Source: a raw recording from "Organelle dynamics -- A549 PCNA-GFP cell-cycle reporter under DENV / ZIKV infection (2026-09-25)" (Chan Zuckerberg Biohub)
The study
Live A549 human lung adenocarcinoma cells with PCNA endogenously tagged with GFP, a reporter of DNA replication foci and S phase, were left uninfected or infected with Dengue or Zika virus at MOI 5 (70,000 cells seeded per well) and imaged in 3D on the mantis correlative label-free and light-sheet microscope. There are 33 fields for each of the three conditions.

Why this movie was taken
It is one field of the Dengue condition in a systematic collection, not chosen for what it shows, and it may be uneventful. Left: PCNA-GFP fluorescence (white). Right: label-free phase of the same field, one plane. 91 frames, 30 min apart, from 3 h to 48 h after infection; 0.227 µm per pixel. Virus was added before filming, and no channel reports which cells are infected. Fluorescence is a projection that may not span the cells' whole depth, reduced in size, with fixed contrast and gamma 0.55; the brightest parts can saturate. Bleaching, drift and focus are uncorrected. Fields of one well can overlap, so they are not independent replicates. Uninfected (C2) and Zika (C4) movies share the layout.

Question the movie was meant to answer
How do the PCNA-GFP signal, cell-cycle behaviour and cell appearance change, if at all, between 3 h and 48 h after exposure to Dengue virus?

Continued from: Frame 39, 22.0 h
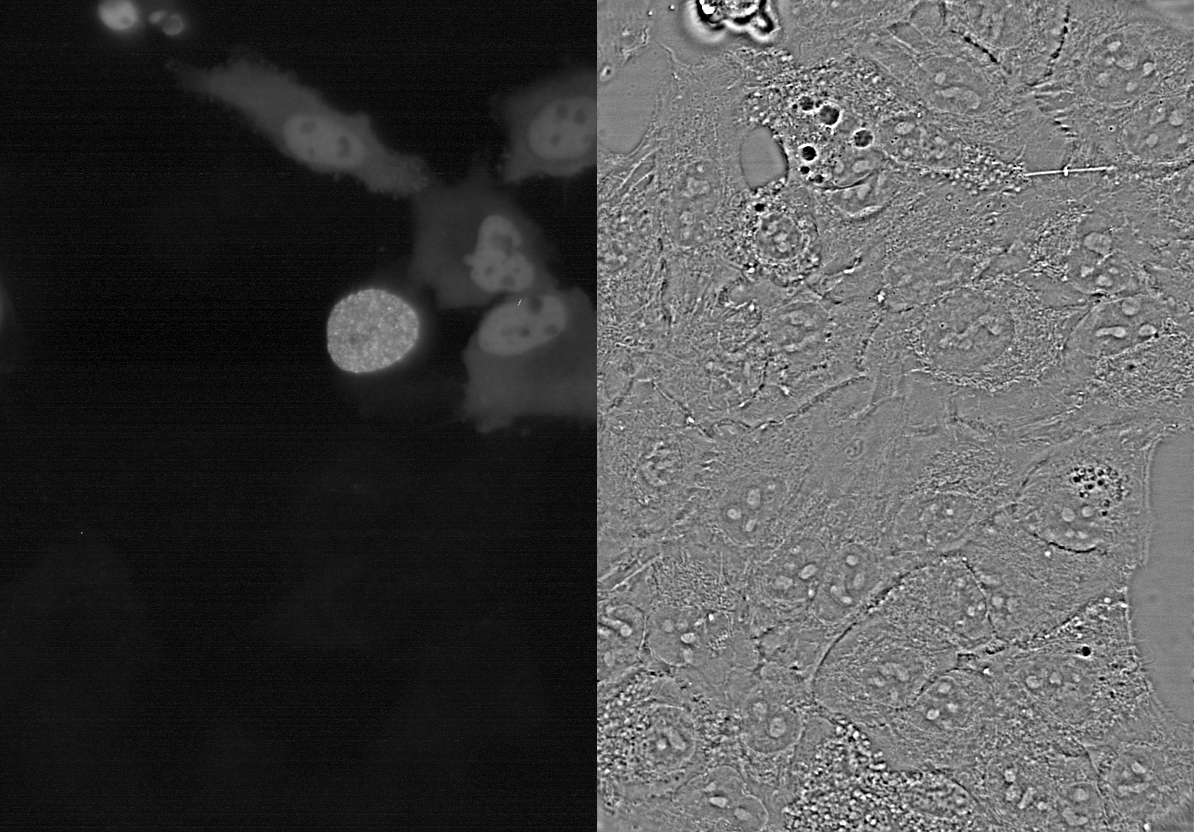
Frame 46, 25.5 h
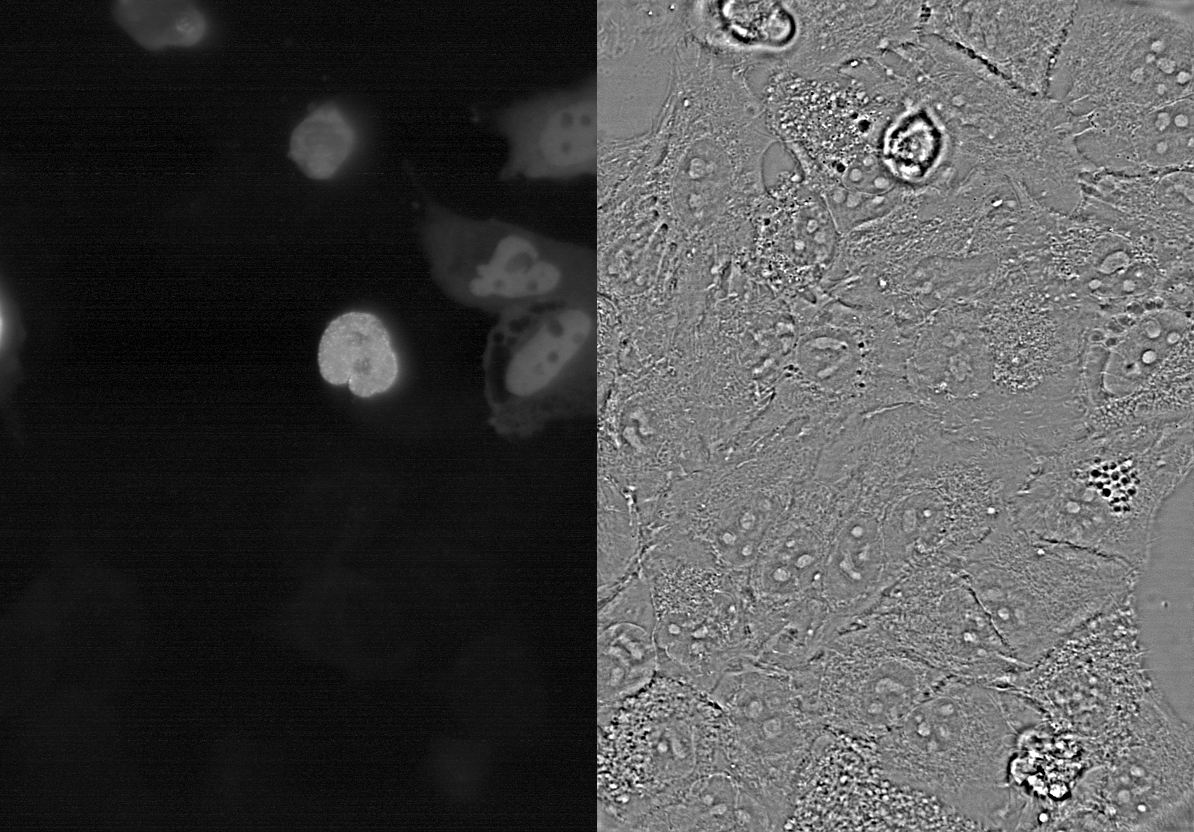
The left-hand upper-right daughter is dying, the clearest death so far. This G1 cell is elongated at 22.0 h, retracts and blebs by 22.5 h, is a compact body by 23.0 h and becomes refractile by 24.5 h. PCNA-GFP loses its nuclear outline but stays in the body, which suggests apoptosis-like contraction without gross early leakage. Mitosis is unlikely: it showed no S phase and stays compact without dividing. The beaded bridge to its sister is still stretched between them at 22.5 h and is gone by 23.0 h, so it was lost as this cell collapsed; the sister remains flat. A dim cell at the lower right also becomes a blebbed cluster by 24.0 h and shrinks. The tagged top-edge body stays rounded and by 25.0 h shows a dim PCNA-GFP balloon beside a bright remnant, so both are probably dying or dead.

The left central cell is probably ending S phase, about 14 h after its first foci. Its foci sharpen to 23.5 h, then PCNA becomes smoother by 25.5 h as its nucleus shrinks and develops a deep cleft. It never forms the large late-S clumps of the other two tagged cells, so clamp loss in an ailing cell is an alternative. The lower right-central daughter accumulates vacuoles that exclude PCNA from 25.0 h, possibly swollen endosomes or ER. Death and vacuolation could reflect Dengue, but stress or phototoxicity could also explain them, and infection is unmarked.

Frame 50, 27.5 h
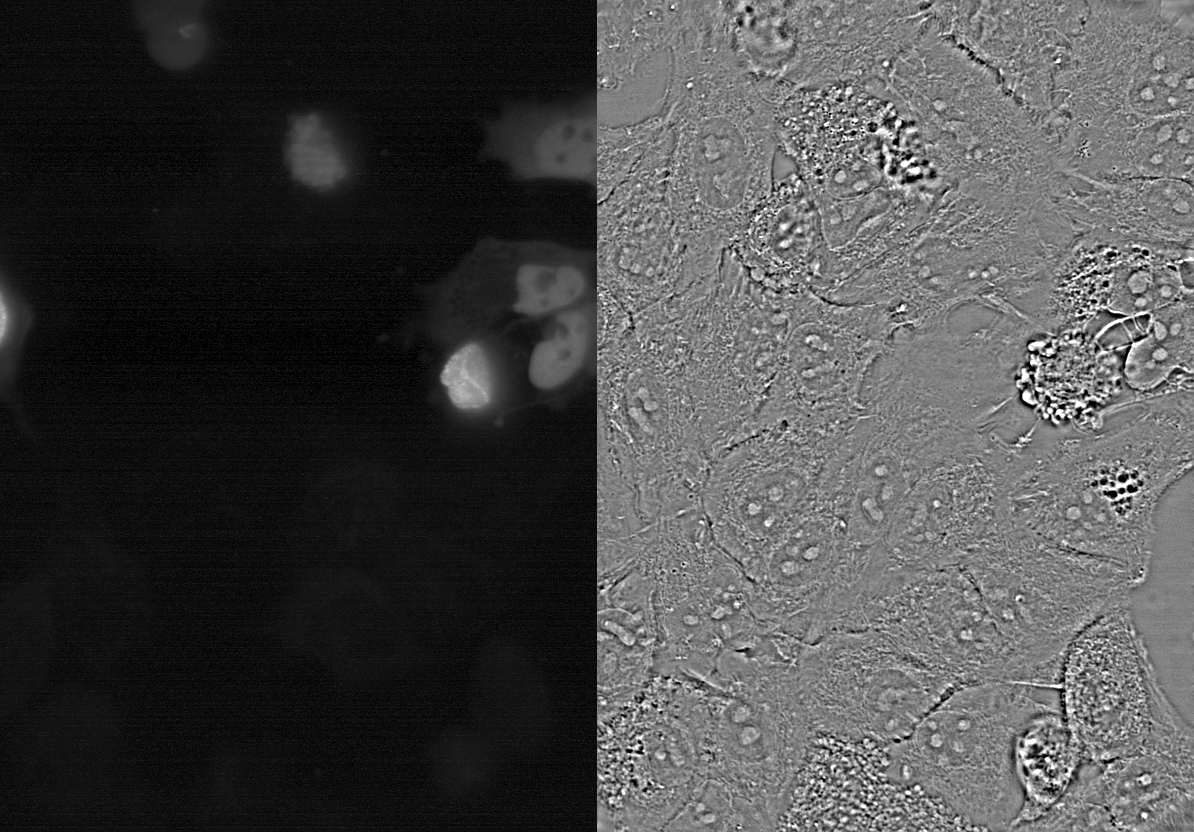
The left central cell collapses within 30 min, probably dying soon after finishing S phase. Its nucleus stays cleft but otherwise intact to 27.0 h, with PCNA largely smooth and only faint mottling, so it was probably in late S or G2. By 27.5 h the cell has pulled into a granular, blebbed mass against its right-hand neighbours, leaving retraction fibres and a smooth space behind. Its nucleus is much smaller, with a bright crease, probably a fold. PCNA-GFP remains nuclear rather than filling the cell, which argues against mitosis after envelope breakdown and suggests actomyosin contraction with nuclear shrinkage, as in early apoptosis. Recovery is not excluded.

In the lower right-central daughter, vacuoles enlarge until only thin PCNA-containing strands separate them. Its sister becomes more granular, yet both nuclei stay smooth with clear nucleoli. The dying upper-right daughter breaks into knobbly blebs but retains GFP, supporting apoptosis. A Dengue contribution is plausible as these changes accumulate, but infection remains unmarked.

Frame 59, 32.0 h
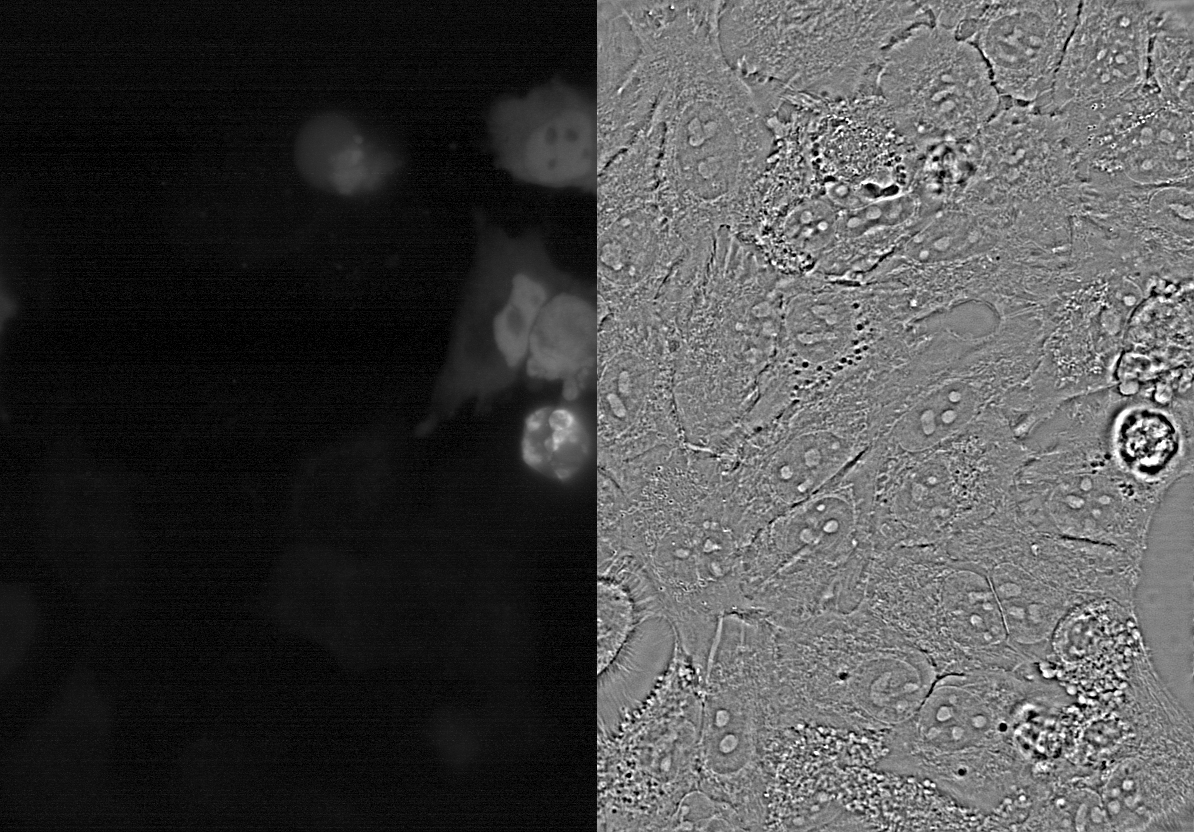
The left central cell has died by apoptosis-like fragmentation, ruling out the recovery left open at 27.5 h. Its nucleus is compact with small bright PCNA-GFP blebs at 28.0 h and breaks into several bright pieces by 28.5 h, and by 30.0 h the cell is a round, refractile body with clumped signal. These clumps are probably condensed nuclear or cytoplasmic fragments, not replication foci.

The upper-right dying daughter reaches a later stage. It stays compact to 30.5 h, smooths into a ball by 31.0 h, then swells into a dim balloon beside a brighter remnant, probably secondary necrosis as its membrane loses osmotic control. Its sister blebs briefly but stays flat.

Between 31.0 and 32.0 h, the lower, vacuolated right central daughter rounds up with a blebbed border and loses its clear nuclear outline. With no S phase seen since its division, death is likelier than mitosis.

Among dim cells, division continues. A granular lower-right cell is round at 28.0 h and becomes two blebbed daughters by 28.5 h, which then spread as granule-packed cells. A cell at the top edge is round at 29.0 h with a bar that is probably its metaphase plate, and another rounds on retraction fibres at the lower left at 32.0 h. Dengue remains a plausible but unproven cause of the deaths.

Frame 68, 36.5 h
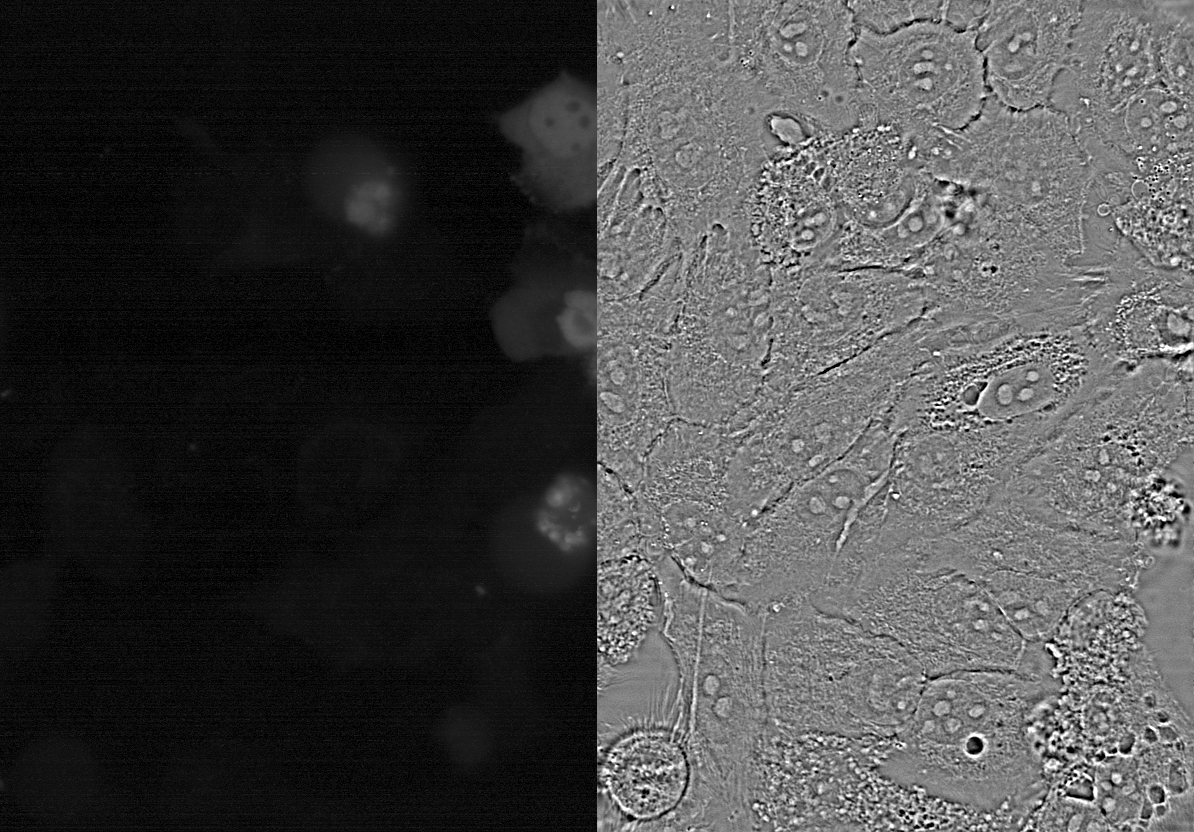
The left central dead cell has progressed to secondary necrosis, following the same course as the upper-right one. It loses its sharp, refractile outline by 33.0 h, as a dim PCNA-GFP balloon swells from one side, and the balloon grows fainter and wider by 36.5 h. Its membrane is probably failing, so soluble PCNA dilutes or leaks while condensed fragments keep the clumped signal.

The surviving right central daughter withdraws its long tail between 33.0 and 34.0 h and keeps a nucleus pierced by a large dark area, without replication foci. Its rounded sister becomes a blebbed mass with clumped PCNA-GFP. It slips largely past the field edge by about 35.5 h without having divided or respread, which makes death more likely. The flat upper-right sister also shows no foci, over 22 h after its birth, consistent with prolonged G1 or arrest.

A dim central cell rapidly acquires crowded perinuclear vesicles and one large vacuole by 36.0 h. Yet another dim cell at the lower left rounds on retraction fibres by 36.5 h, so apparent mitotic entry persists alongside damage. A Dengue contribution remains unproven.

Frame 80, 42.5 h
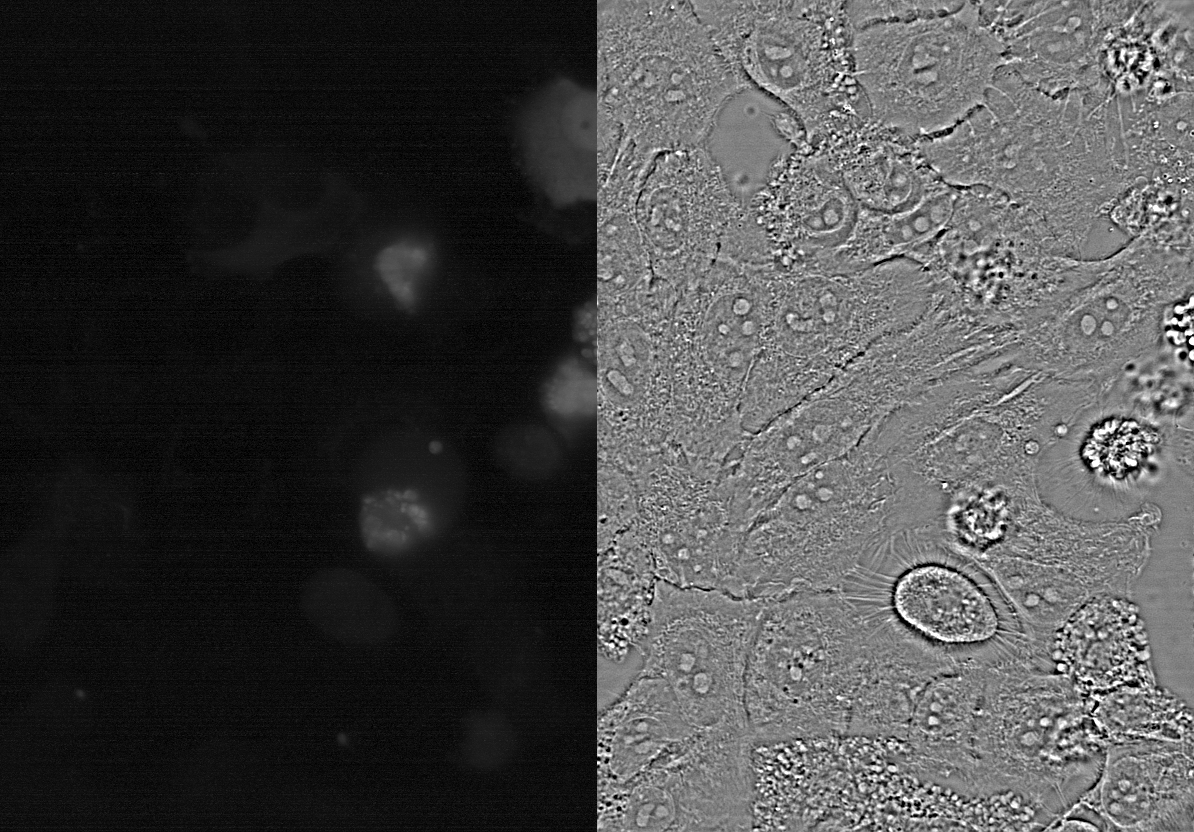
The surviving right central daughter dies, so both daughters of that division now appear lost. Its outline breaks into blebs by 37.5 h, and it becomes a compact ball with many PCNA-GFP specks by 39.5 h. With the cell collapsed, these are probably condensed fragments, not replication foci. The second PCNA-GFP-positive body that moves in beside it from the field edge by 37.5 h is probably its collapsed sister, still rounded and undivided. Two dim cells, near the right-hand gap and at the upper right, also become compact blebbed bodies by 39.5 and 40.5 h and stay so without dividing, so death is likelier than mitosis.

The dim vesicle-crowded cell instead seems to recover: its vesicles thin from about 40 h, and by 42.5 h a flat cell with clear nucleoli lies there. If it is the same cell, its vacuolation was a reversible stress rather than commitment to death.

Division probably continues. Two lower cells are fully round on radiating retraction fibres at 39.5 h. They give way to smaller, partly rounded cells by 40.0 to 40.5 h, probably daughters, which are flat with visible nucleoli by 41.5 h. Another cell rounds on retraction fibres at 42.5 h. Deaths and cycling coexist, and Dengue's role remains unproven.

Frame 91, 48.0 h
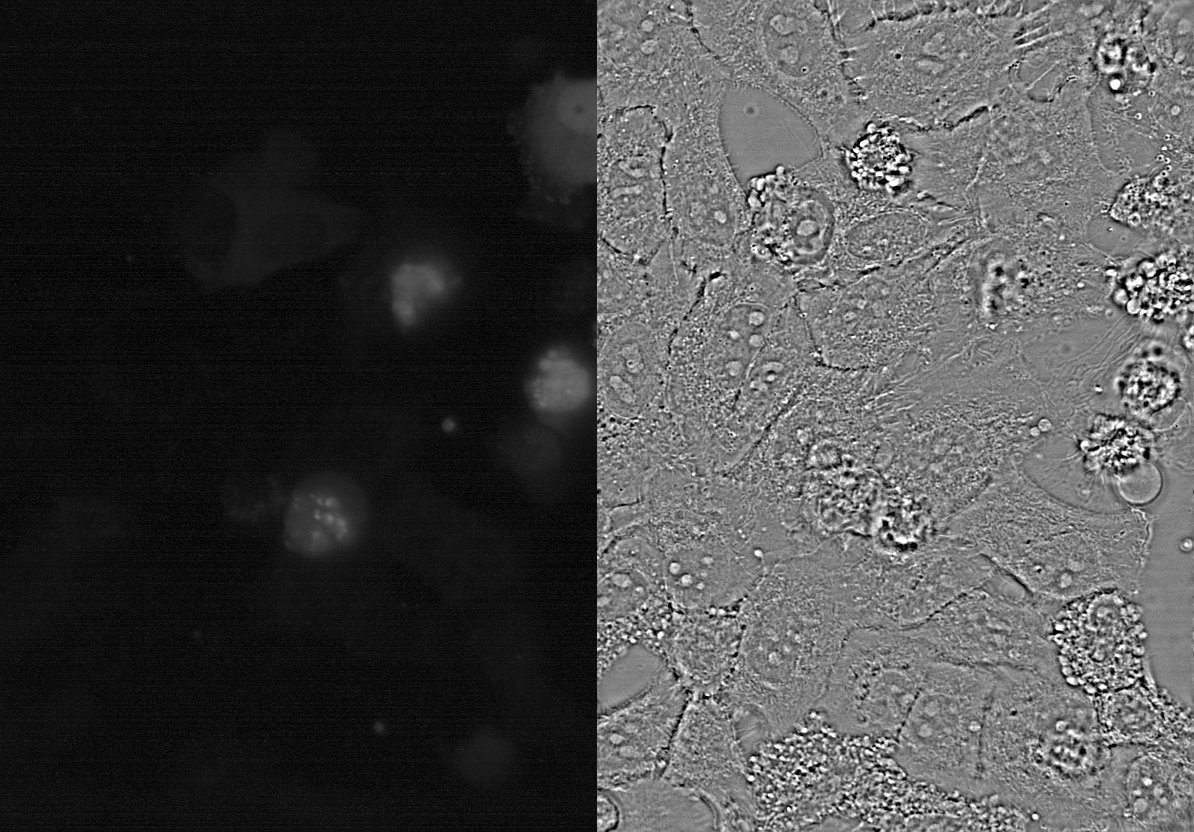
The sheet ends with division and death still running side by side. The rounded lower cell splits into two adjoining daughters at 43.0 h, which are flat by 43.5 h. A left-central cell shows a rosette of condensed chromosomes at 44.5 h, rounds on retraction fibres at 45.0 h and is replaced by flat cells by 45.5 h, so it probably divided. A lower-left cell completes the sequence most clearly: a double bar across its middle at 47.0 h fits metaphase or early anaphase, the bars have moved apart by 47.5 h, and two daughters meet at a narrow junction at 48.0 h.

Beside the central PCNA-speckled body, a dim cell contracts by 45.5 h into a granular mass on retraction fibres and remains blebbed without dividing, so it is probably dying. A body near the right-hand gap grows a smooth balloon by 46.0 h, consistent with membrane failure. Near the upper gap, one cell blebs around an intact nucleus and its neighbour compacts by 47.5 h; their fate is open.

The PCNA specks persist in the collapsed body, supporting fragments over replication foci. The flat upper-right sister survives with a smooth nucleus in the part still in view, 34 h after its birth. No clear S-phase nucleus remains, but too few tagged cells survive to infer a replication block, and no marker reports which of the dying cells were infected.

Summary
PCNA loads onto DNA at replication sites and is released as forks finish, so its foci trace S phase, while phase shows shape, division and death. In this Dengue-exposed field, early tagged A549 cells cycled normally. The upper-right cell passed from late S to smooth G2 by 10.5 h, entered mitosis at 13.5 h and divided by 14.0 h. The right central cell lost its foci by 15.5 to 16.0 h and divided at about 18.0 h. The left central cell entered S phase at about 11.5 to 12.0 h and kept foci until roughly 25.5 h.

Death became evident from about 21 h. A tagged cell at the top edge condensed and fragmented by 21.5 to 22.0 h. One upper-right daughter contracted from 22.5 h, and the left central cell collapsed at 27.5 h and fragmented. One right central daughter became vacuolated from 25.0 h and rounded at 31 to 32 h, and its sister collapsed at 37.5 h. Some bodies swelled, probably through secondary necrosis. Dim cells kept dividing to the end while others collapsed beside them.

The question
The movie answers partly: it shows what changed, but not whether Dengue caused it. S-phase entry, S-phase completion and mitosis all occurred after exposure (10.5 to 18.0 h), and dim cells divided through 48.0 h, so there was no general cell-cycle block. PCNA shifted from bright nuclear foci (3.0 h) to smooth nuclei with more cytoplasmic signal (25.5 h), then largely to dim or speckled collapsed bodies (48.0 h). In three uninfected fields of the same experiment, tagged cells stayed bright, new S phases continued to 48 h and few cells collapsed. A second Dengue field gathered many blebbed and ballooned bodies late. Bleaching alone therefore cannot explain the loss, and extra death in the Dengue well is likely. With one well per condition and no infection marker, a well effect or spontaneous death in individual cells cannot be excluded. The smooth G1-like daughters are not by themselves a Dengue effect, since uninfected daughters look alike. In other work, Dengue-infected A549 cells lowered many cell-cycle proteins (PMC3966871); one field with few tagged cells cannot test that.

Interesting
1. The left central cell spent about 14 h in S phase, similar to two S phases of about 13 to 15 h timed in uninfected fields, so its length is not a sign of stress. It differed in its end: it lacked the large late-S clumps, its nucleus shrank and became cleft as its foci faded, and it collapsed within about 2 h. Failed late replication or clamp loss in a dying cell might explain this, but confidence is low from one cell. Score late-S clumps before death across conditions, with γH2AX and viral-antigen staining.

2. Daughters of the two tagged divisions showed no replication foci while in view and kept much PCNA in the cytoplasm. Uninfected daughters do this too, some for over 24 h while others re-enter S phase, so long G1 or quiescence is probably normal here; in other unperturbed cells it follows p21 accumulated after replication damage in the mother (PMC5364389). What sets this field apart is that three of the four probably died. Confidence is moderate for the pattern, low for the cause. Stain p21, phospho-Rb and viral antigen.

3. The upper-right sisters stayed joined by a strand with a midbody-like bead for about 8.5 h after dividing. It was still stretched between them when one retracted at 22.5 h and was gone by 23.0 h. Delayed abscission or trapped chromatin might have contributed to that death, but confidence is low. Image tubulin, CHMP4B and DNA live, and test whether bridge duration predicts death.

